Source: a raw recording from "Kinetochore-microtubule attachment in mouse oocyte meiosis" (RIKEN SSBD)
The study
The authors ask how the stability of attachments between kinetochores and spindle microtubules is controlled in space and time during meiosis I in mouse oocytes, including the roles of kinases and of the phosphatase PP2A.

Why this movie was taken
It is one of a set of recordings of oocytes expressing different PP2A regulatory subunits (PR72, B55, B56) tagged in the same way, apparently to compare where they go. Here green is PR72 fused to three mEGFPs (the file name says B2alpha, presumably B''alpha); magenta is H2B-mCherry, marking chromosomes. No drug or other treatment is stated. Left: fluorescence, maximum projection of 17 planes 1.5 µm apart, so depth is lost. Right: transmitted light, middle plane only. 60 frames about 15 min apart, 0 to 887 min; 30 µm field, 0.068 µm per pixel. The meiotic stage at the first frame is not recorded. Images are smoothed, gamma 0.8, with one fixed contrast per channel for this movie, so a weak channel may show mostly background; bleaching is uncorrected. Whole-field jumps are probably the microscope re-centring on the chromosomes. The recording was not selected for what it shows and may be uneventful.

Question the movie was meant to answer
Where is the PR72 fusion relative to the chromosomes, and does this change over time?

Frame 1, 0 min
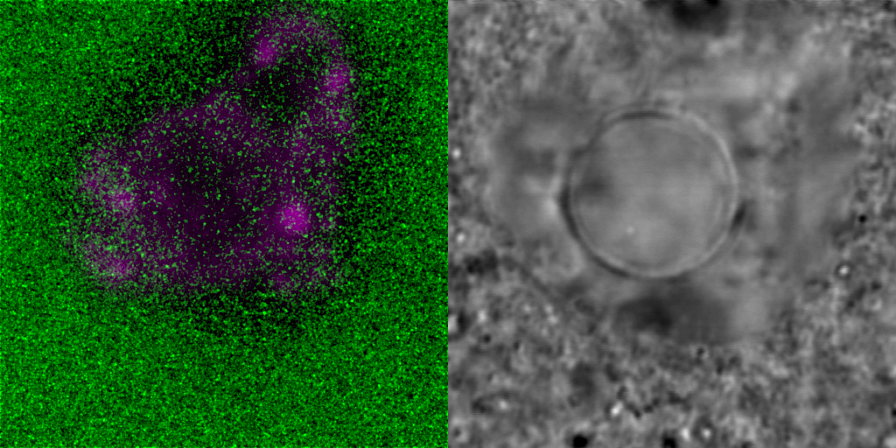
This is a fully grown mouse oocyte still in prophase I, with its large nucleus, the germinal vesicle, apparently intact. In transmitted light, smooth nucleoplasm surrounds a round body about 11 µm wide, which is the nucleolus, and granular cytoplasm lies beyond. H2B-mCherry marks uncondensed chromatin draped around the nucleolus, with a few brighter foci, probably heterochromatin clusters, and no separate bivalents yet.

From other work, rising CDK1 activity breaks down the nuclear envelope, chromosomes condense into 20 bivalents, and a spindle assembles without centrioles. Over hours, kinetochores gain stable microtubule attachments before homologues separate and a polar body is extruded. Kinases such as Aurora B/C destabilise attachments, and PP2A opposes them. PP2A's regulatory subunit helps decide where the phosphatase acts: B56 is known to be recruited to kinetochores, whereas PR72 belongs to another family. This recording asks whether PR72 goes to chromosomes too.

For now, PR72-3mEGFP is mostly cytoplasmic: its diffuse, grainy signal drops over the nucleus and is not concentrated at the chromatin foci. That fits a large fusion kept out by a closed envelope, though the weak signal may include cell background. Exclusion says nothing yet about chromosome binding, which can be judged only once the envelope opens.

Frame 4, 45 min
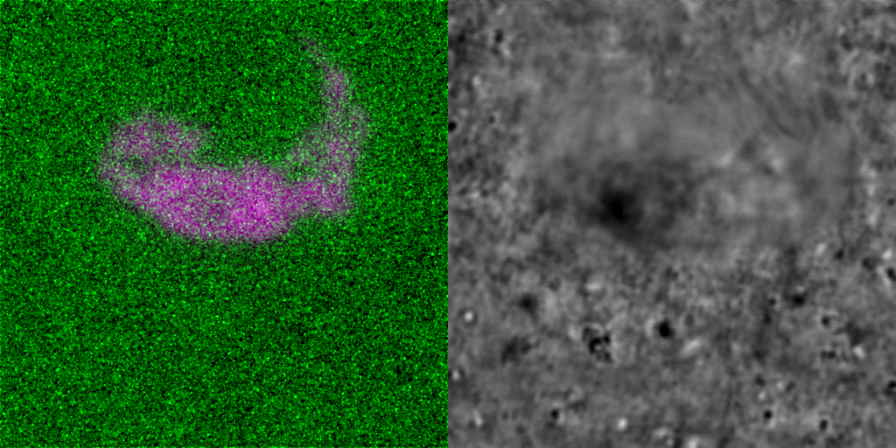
The oocyte has resumed meiosis: its nuclear envelope broke down between 30 and 45 min. Until then the nucleolus stayed round and sharp and PR72-3mEGFP stayed out of the nucleus; by 45 min the nucleolus has gone and the PR72 signal fills the former nuclear space. Rising CDK1 activity, not measured here, probably drove this by disassembling the lamina, pores and nucleolus.

The H2B-mCherry chromatin has drawn together from a sheet around the nucleolus into a brighter, compact crescent with trailing arms. Condensation and loss of the nucleolar scaffold would explain this, though individual bivalents are not resolved.

Organelles still lag behind, leaving a smooth zone in transmitted light, so the rapid evening-out of PR72 fits entry of a soluble protein better than organelle autofluorescence. With the barrier gone, PR72 is about as strong over chromatin as around it, with no kinetochore-like foci. It has access but shows no visible enrichment, although a weak bound pool could hide in this noisy projection.

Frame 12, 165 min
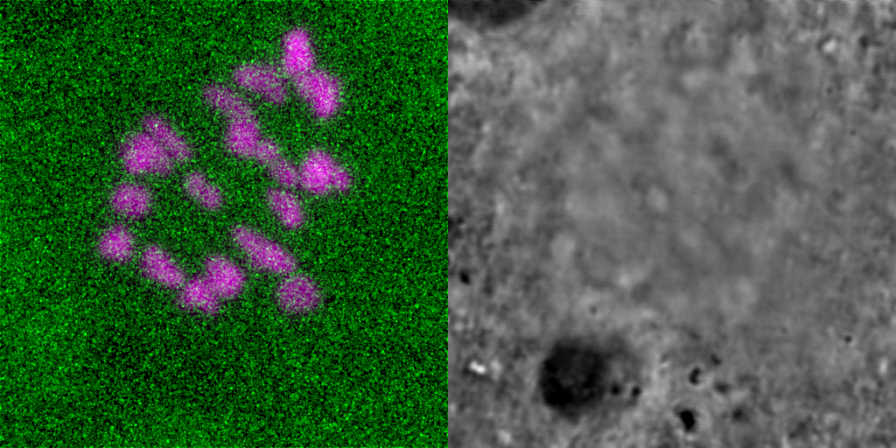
The oocyte is now in prometaphase I, about two hours after envelope breakdown, and its chromosomes have become separate bodies. The H2B-mCherry mass was still continuous at 60 min and had begun to shed separate pieces by 75 min. It now forms mostly distinct short rods and compact lumps, probably bivalents, though overlap in the projection prevents a count of 20. Condensin-driven compaction probably sharpened them.

By 120 min the chromosomes formed an open ring; since then some have appeared in its interior and the group has narrowed slightly. They surround a broad, organelle-poor zone in transmitted light, where a spindle is probably assembling, unseen here. In other mouse oocytes, microtubules push chromosomes outward into a prometaphase belt before stable attachments form. The ring fits that, but this flattened view cannot exclude a shell. There is no metaphase plate yet.

PR72-3mEGFP remains diffuse, with no reproducible foci or coating on chromosomes, and its brightness just fluctuates between time points. Individualisation therefore brings no detectable recruitment.

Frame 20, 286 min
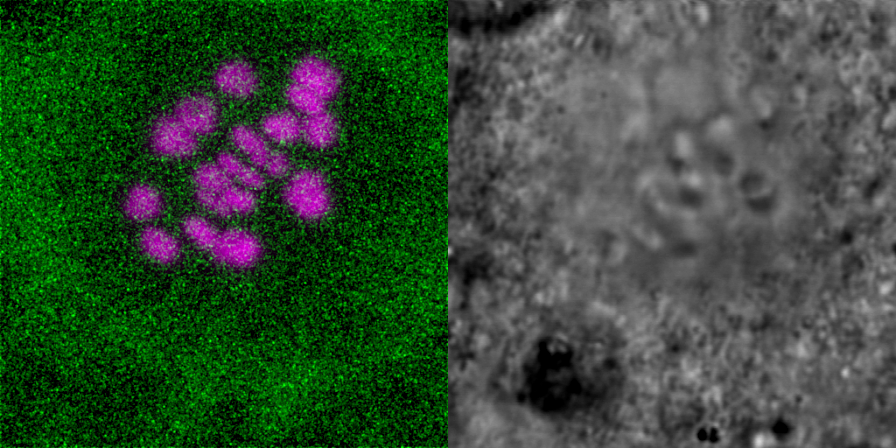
The bivalents are gathering toward the centre of the spindle region. Their ring fills in first: by 210 min rods and round bodies occupy its interior while the group still measures about 23 by 17 µm. It then contracts, fastest between 210 and 226 min, and reaches about 18 by 12 µm by 286 min. Kinesin and chromosome-arm forces, together with maturing kinetochore attachments, probably drive this congression, though microtubules are not labelled. Many bivalents also look shorter and rounder, through further compaction or because they are seen more end-on. No plate is evident, but a plate viewed face-on could look similarly broad.

PR72-3mEGFP still makes no foci or coating on the bivalents. Instead, from about 226 min its signal becomes weaker around the chromosomes than in the outer cytoplasm, to about 0.7 of it by 286 min, and this dim area roughly matches the organelle-poor zone. PR72 may be partly excluded from the spindle or associated with organelles; autofluorescence from organelles packed around the zone could give the same pattern. The last is favoured by companion recordings: one PR72 oocyte lacks the dim zone, and one B56 oocyte has it.

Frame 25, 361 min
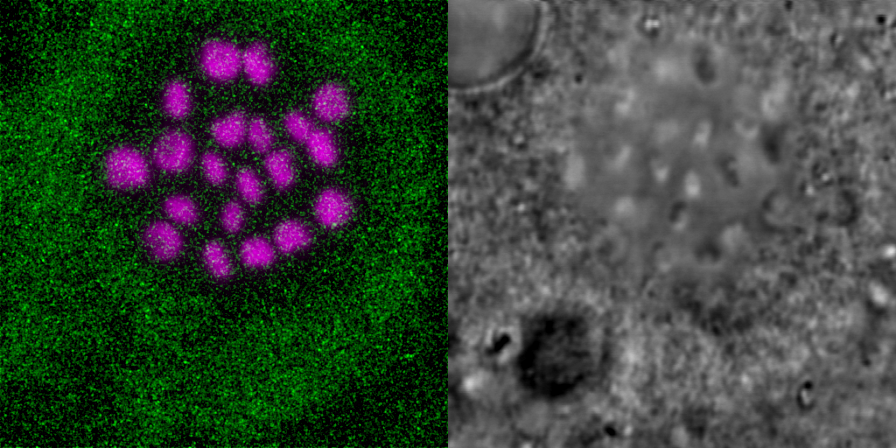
The bivalents have most likely settled into a metaphase I plate, seen roughly face-on down the spindle axis. Between 286 and 331 min the crowded central group of H2B-mCherry bodies loosens, and by 361 min about 20 separate round or oval bodies can be counted, matching the mouse's 20 bivalents. The array becomes rounder over the same period, from about 18 by 12 to 17 by 15 µm. By 346 min many bivalents lie in focus across the single transmitted-light plane, as expected of one shallow layer; at 286 min only a central few did. From 331 to 361 min the whole array also turns about 25° in one direction while large cytoplasmic inclusions nearby keep their bearing, so the spindle probably swivels about its own long axis. All this favours the face-on view raised earlier. Spindle poles pulling homologous kinetochores apart would align bivalents along the axis and make them look short and round, but neither attachments nor poles are visible. Homologues have not visibly separated.

PR72-3mEGFP remains depleted around the chromosomes, matching the organelle-poor spindle zone, with no persistent foci on them. Biorientation, if achieved, therefore brings no detectable PR72 recruitment.

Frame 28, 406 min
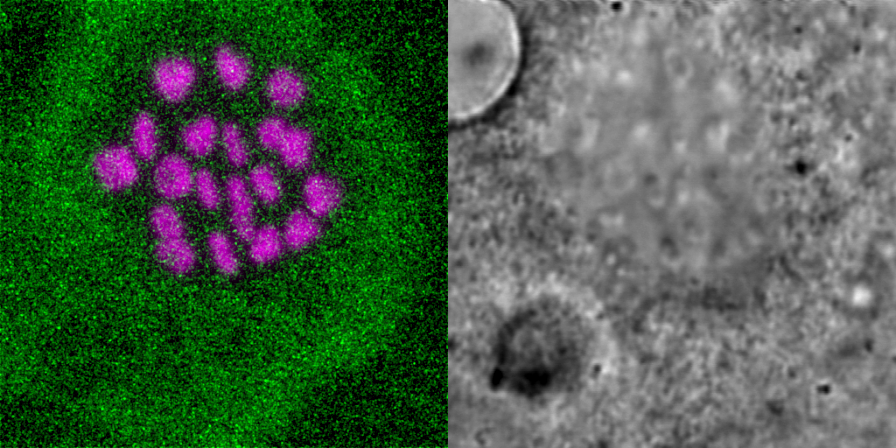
The oocyte appears to be holding in metaphase I, about six hours after envelope breakdown, with no anaphase onset. About 20 H2B-mCherry bodies can still be followed, and their array stays near 16 µm wide with most neighbours keeping their places. Bivalents shift only locally: one pair moves apart while several others crowd or overlap. The homologues therefore probably remain joined by chiasmata and distal cohesion. In other mouse oocytes, stable attachments mature around now, and the spindle checkpoint delays cohesin cleavage; neither is measured here.

Several inner bivalents look slimmer and longer by 406 min, with roughly parallel long axes. The spindle may be tilting slightly from our line of sight, or tension may be stretching them, but the change is small.

PR72-3mEGFP brightens by about a third in the cytoplasm by 406 min, and slightly over the chromosomes, but transmitted light brightens by about a third at the same time. The illumination or detection therefore probably changed, rather than the protein. Its specks on bivalents change between time points like noise, so no PR72 recruitment is evident. Organelle association or autofluorescence could still explain the surrounding signal.

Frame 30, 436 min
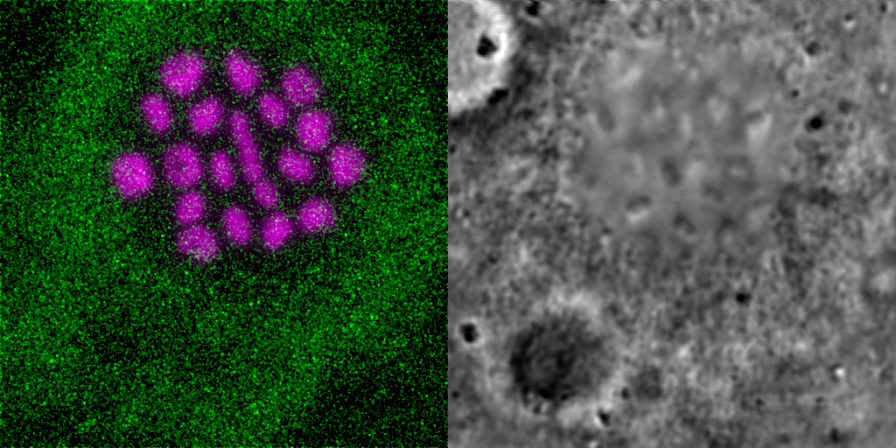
The oocyte is still in metaphase I, with its homologues joined: 20 bivalents can be accounted for, and none has split into a separating pair. The spindle is making only small adjustments. The array as a whole turns by roughly 6° by 421 min and then holds. Touching neighbours at the plate's edge come apart, some by 421 min and others by 436 min, so most bivalents now stand alone. Near the centre, two bivalents that were separate at 421 min line up end to end and look like one long rod. This is probably overlap in projection rather than stretching.

Several bivalents that looked slim and parallel at 406 min are shorter and rounder again. That favours a small, reversible rocking of the spindle over a lasting rise in tension, though microtubules remain unseen.

PR72-3mEGFP dims across the cytoplasm by 436 min, undoing its earlier rise, and transmitted light dims with it, so neither change is good evidence of regulation. It stays lowest around the bivalents, with no consistent chromosomal foci.

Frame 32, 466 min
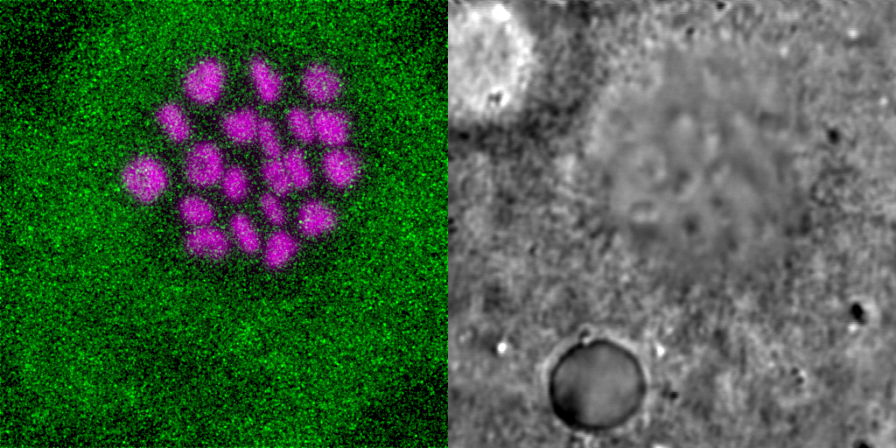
The oocyte remains in metaphase I. All 20 bivalents can still be accounted for, and no homologues have separated, about seven hours after envelope breakdown. The spindle is rearranging its chromosomes only slightly. The long central rod shortens by 451 min and resolves into two bivalents by 466 min, confirming that it was an overlap rather than one stretched chromosome. One inner bivalent moves in beside the lower of these. Another, near the plate's edge, moves toward the outer row at 451 min and returns by 466 min. By 466 min the array has also swung about 5° back, against its earlier direction of turning. Such movements fit bivalents held by opposing microtubule forces in a gently rocking spindle, although neither kinetochores nor microtubules are visible. The array narrows by only about 1 µm, and the plate shows no sign of breaking up.

PR72-3mEGFP brightens again in the cytoplasm by 466 min and slightly over the chromosomes. Transmitted light rises a little too, and the earlier fluctuation was reversible, so it is weak evidence of regulation. The fusion stays lowest in the spindle region, and its specks on bivalents do not persist, so there is still no detectable recruitment.

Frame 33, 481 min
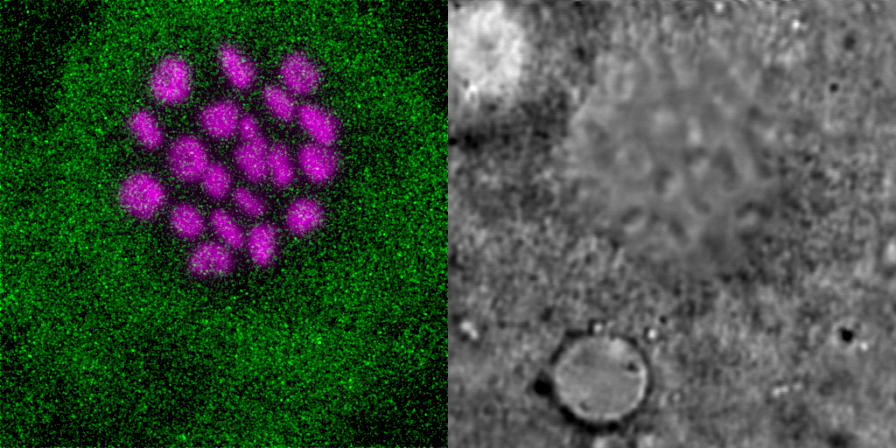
The oocyte is still in metaphase I: all 20 bivalents remain, and none has split into separating homologues, so the chiasmata and distal cohesion probably still hold. The array turns by about 5°, most visibly in the outer bivalents along one side and the top, and some slim inner bivalents tilt the same way. This undoes the opposite swing between 451 and 466 min, leaving no net turn over the half hour. It therefore looks like back-and-forth rocking about the spindle axis rather than a progressive twist, though the spindle itself is not visible.

One bivalent near the edge again moves toward the outer row, repeating its excursion at 451 min and parting from its touching neighbour. Such back-and-forth movement fits balanced, dynamic attachments. The array remains about 15 µm across, with a rounder outline.

PR72-3mEGFP dims again in the cytoplasm, reversing its latest rise, as transmitted light also dims. It remains lowest around the bivalents, with no consistent foci on them, so the rocking comes with no detectable recruitment.

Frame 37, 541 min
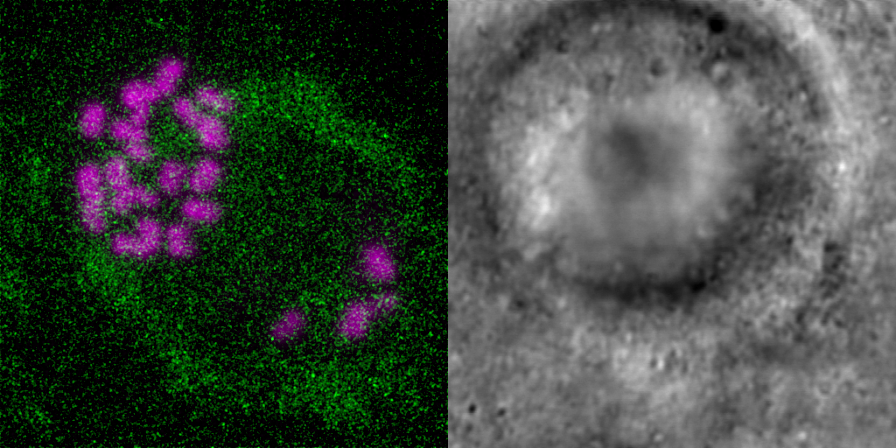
The oocyte has entered anaphase I: its homologues separated between 526 and 541 min, about eight hours after envelope breakdown. From 496 to 526 min the bivalents lengthen along a shared diagonal without splitting; one goes from nearly 3 to over 4 µm. This is probably a sustained spindle tilt exposing their long axes, perhaps with some stretching.

By 541 min about 20 smaller H2B-mCherry bodies, probably separated homologues, lie on one side, with at least four more about 16 µm away along that diagonal. The rest of the second set probably lies outside the imaged volume, so equal segregation cannot be judged. APC/C-driven separase activation probably cleaved arm cohesin. A rounded outline about 23 µm wide in transmitted light may be a forming polar body seen face-on, but cytokinesis is unconfirmed.

PR72-3mEGFP forms a faint rim around a dark zone between the sets, probably the spindle. Its dimming may reflect a new focal depth, and specks on chromosomes match its diffuse signal, so recruitment remains undetected.

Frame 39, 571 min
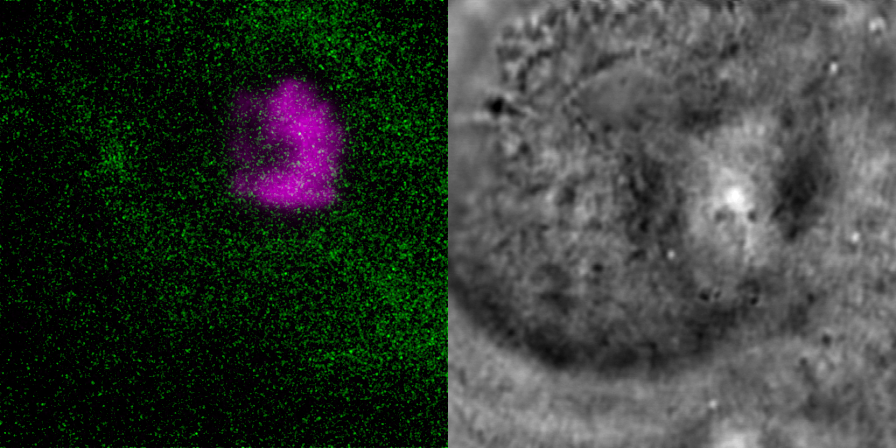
The oocyte has moved from anaphase into a telophase I-like state: by 571 min, one visible chromosome set has packed into a single crescent or hollow mass of H2B-mCherry, about 8 by 9 µm. At 541 min the larger set still consisted of separate bodies spread over about 12 µm. At 556 min almost no chromatin lies in the imaged volume, so the clustering happened unseen within this half hour. In other mouse oocytes, sets cluster after reaching the poles, but the egg's chromosomes form no interphase nucleus before meiosis II. Which set this is, and where its partner lies, cannot be told.

A large, granular, rounded body now dominates transmitted light and appears to include the chromatin. It supports a polar body viewed face-on, though no furrow is visible and completed cytokinesis remains unconfirmed.

PR72-3mEGFP is weak, diffuse and uneven, with no coating of the compact chromatin. Its new pattern may reflect the changed imaging volume, so tight clustering brings no evident recruitment.

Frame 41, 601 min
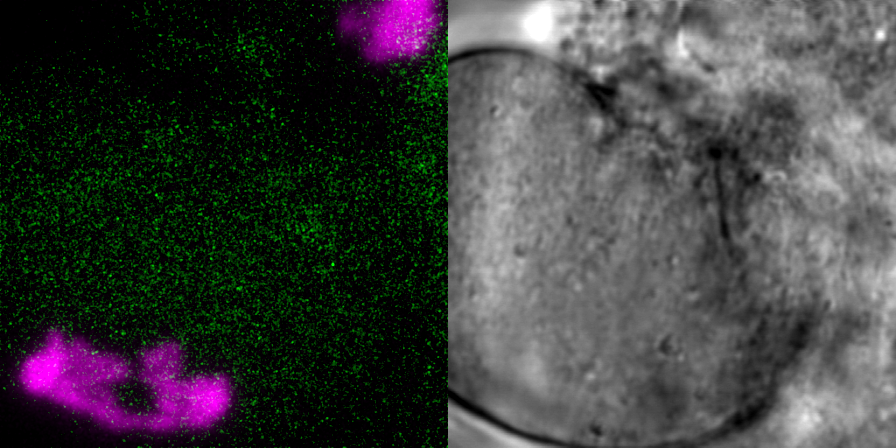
The oocyte has divided unequally and now carries a first polar body. By 601 min a membrane-bounded, relatively smooth body about 26 µm across bulges from granular cytoplasm, with a notch where the two meet. Its tight curve is too small for the oocyte itself. Both H2B-mCherry sets now lie in the imaged volume: one beneath the polar body's outer edge, the other on the granular oocyte side, probably the crescent seen at 571 min. Its place inside the polar body at 571 min was therefore probably only overlap in projection.

The sets lie about 30 µm apart, against just over 20 µm at 586 min; spindle elongation may contribute, but tilt and refocusing could too. The polar body's chromatin forms a clumpy, perforated band about 14 µm long, suggesting incomplete merging of clustered chromosomes. Final abscission is not resolved.

PR72-3mEGFP remains diffuse and weak in the polar body and dimmer near the junction. Specks over the oocyte-side chromatin resemble nearby cytoplasm, so segregation brings no evident recruitment.

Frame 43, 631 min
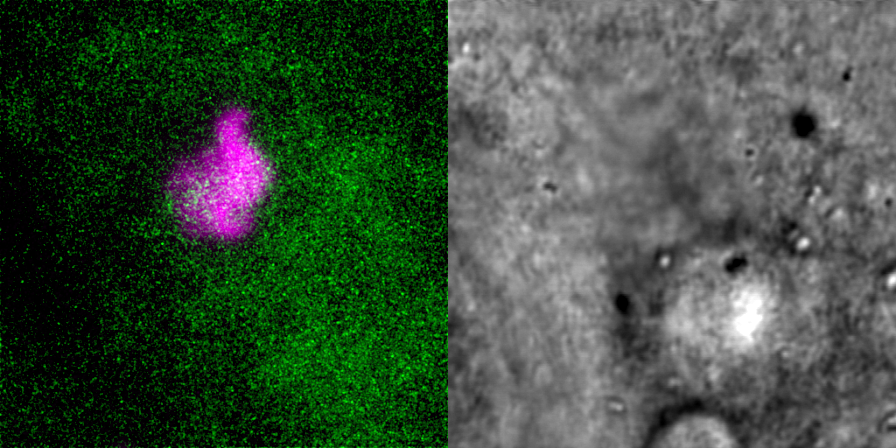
The egg-side chromosomes remain tightly clustered after the first division, about 90 min after anaphase, and have not yet spread onto a meiosis II spindle. The H2B-mCherry mass now looks more solid than at 571 min, measures about 9 by 7 µm, and carries a knob that is sharper by 631 min. The knob could be chromosomes starting to loosen or an edge of the cluster turning into view. A brief interkinesis fits: in other mouse oocytes the chromosomes partly decondense for about 40 min here before individualising again (PMC6680117), while the meiosis I spindle is remodelled into a second one. Microtubules are unlabelled.

At 616 min, a curved border separates the polar body from the oocyte more continuously than before, which fits advancing cytokinesis, though focus has changed. Re-centring on the egg's set then takes the polar body chromatin out of view.

PR72-3mEGFP is brighter in the oocyte cytoplasm, partly because more of it is in view. At 631 min it also averages about 1.4 times brighter over the chromatin than just around it, as an uneven patch across part of the mass, about as bright as the brightest cytoplasm nearby. At 616 min a similar band crosses one edge of the mass and runs on into the cytoplasm, so overlying cytoplasm is likely. Weak association is possible; no kinetochore-like foci appear.

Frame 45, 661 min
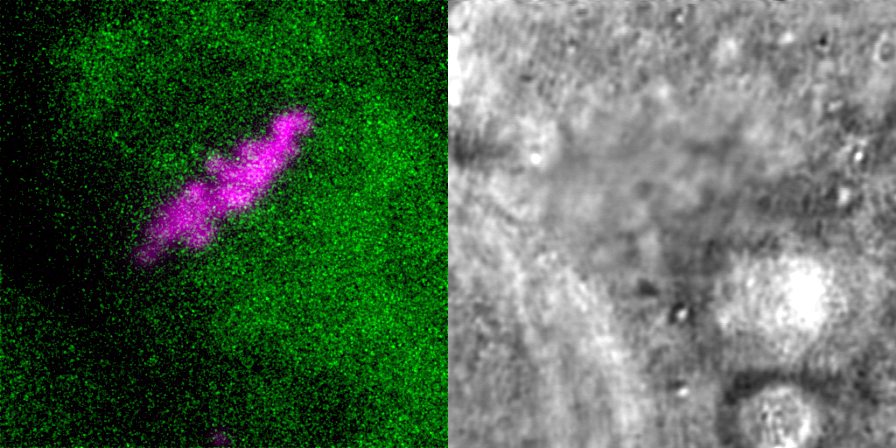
The egg's chromosomes are probably spreading onto a forming meiosis II spindle, about two hours after anaphase I. At 646 min the H2B-mCherry cluster is still about 9 µm across, but a notch has opened in it. By 661 min it is a lumpy band about 15 µm long and 3–4 µm wide, lying within an organelle-poor zone. This could be an early metaphase II plate seen edge-on. In other mouse oocytes, the spindle rebuilds soon after polar body extrusion, and sister chromatids, still joined at their centromeres, attach to opposite poles. The sudden change probably also includes rotation of a mass that was deep along our line of sight, and the uneven outline argues against complete alignment.

The curved border with the polar body is clearer; faint H2B-mCherry entering view near it may be polar body chromatin.

PR72-3mEGFP is brighter in the oocyte cytoplasm and dim just beside part of the band. Specks over chromatin are sparser than at 631 min, weakening the case for association.

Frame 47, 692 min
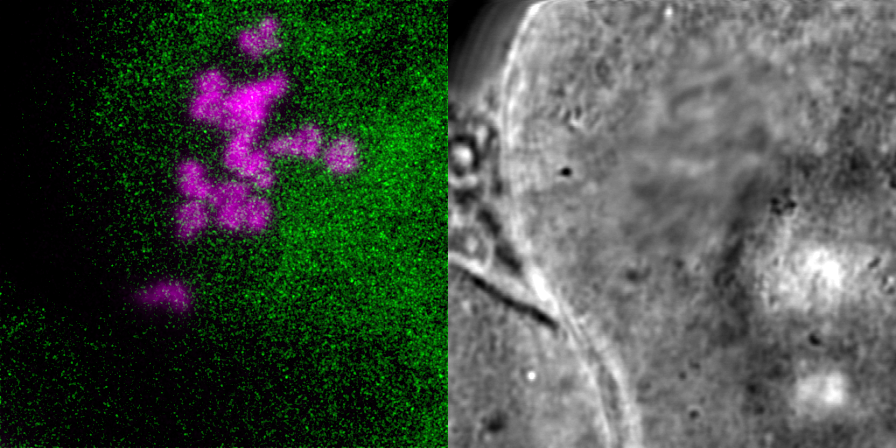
The egg's chromosomes are dispersing as they enter what looks like prometaphase II, so the band at 661 min was probably not an early metaphase II plate. By 677 min the H2B-mCherry band had loosened into a lumpy chain about 21 µm long, with separate bodies at its edges. By 692 min it has broadened to about 12 µm, and many bodies are two-lobed, as expected of dyads, the joined sister chromatids. Overlap prevents a count of 20. In other mouse oocytes, meiosis II chromosomes congress only after a new spindle forms; microtubules probably push these outward within the organelle-poor zone, with some rotation possible. The faint isolated body may be an egg dyad or overlapping polar body chromatin.

Two distinct membranes now separate the oocyte and polar body, which fits advanced or complete cytokinesis, though focus is sharper.

PR72-3mEGFP remains mainly cytoplasmic and weaker around most chromosomes. Specks overlie many dyads without forming paired, kinetochore-like foci, so individualisation brings no clear recruitment.

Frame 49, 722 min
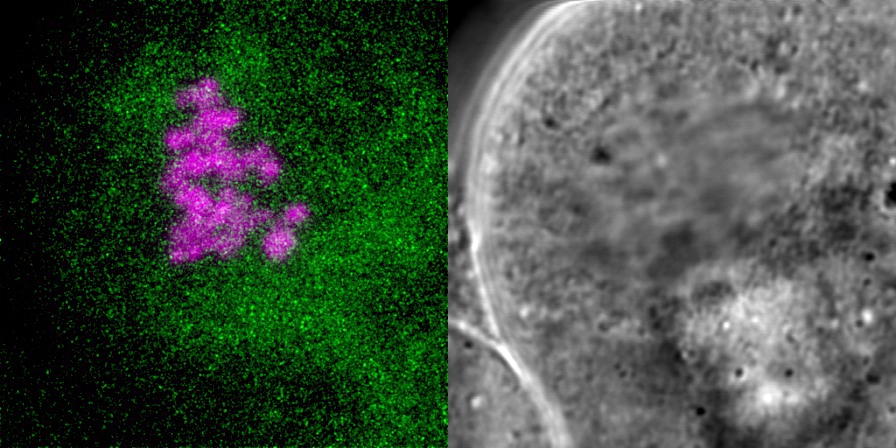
The egg's dyads are gathering back together, as expected when prometaphase II chromosomes congress onto a forming spindle, though no clean metaphase plate exists yet. Most of the gathering occurs by 707 min, when the main H2B-mCherry group shrinks from about 15 to 12 µm long and many elongated bodies share a similar oblique axis. That common alignment suggests a bipolar microtubule array is capturing and orienting them, although spindle tilt could contribute. By 722 min the dyads crowd and overlap, mostly within about 8 µm, with two small bodies still protruding from one side. Faint parallel streaks in the organelle-poor zone could be spindle fibres, but microtubules are unlabelled.

The isolated body lies somewhat closer to the group at 707 min and is gone by 722 min. It may be an egg dyad that joined the others, or chromatin that left the imaged volume.

PR72-3mEGFP remains dim beside the chromosomes and stronger in outer cytoplasm. Fine specks overlie the dyads without kinetochore-like foci, so congression brings no clear recruitment.

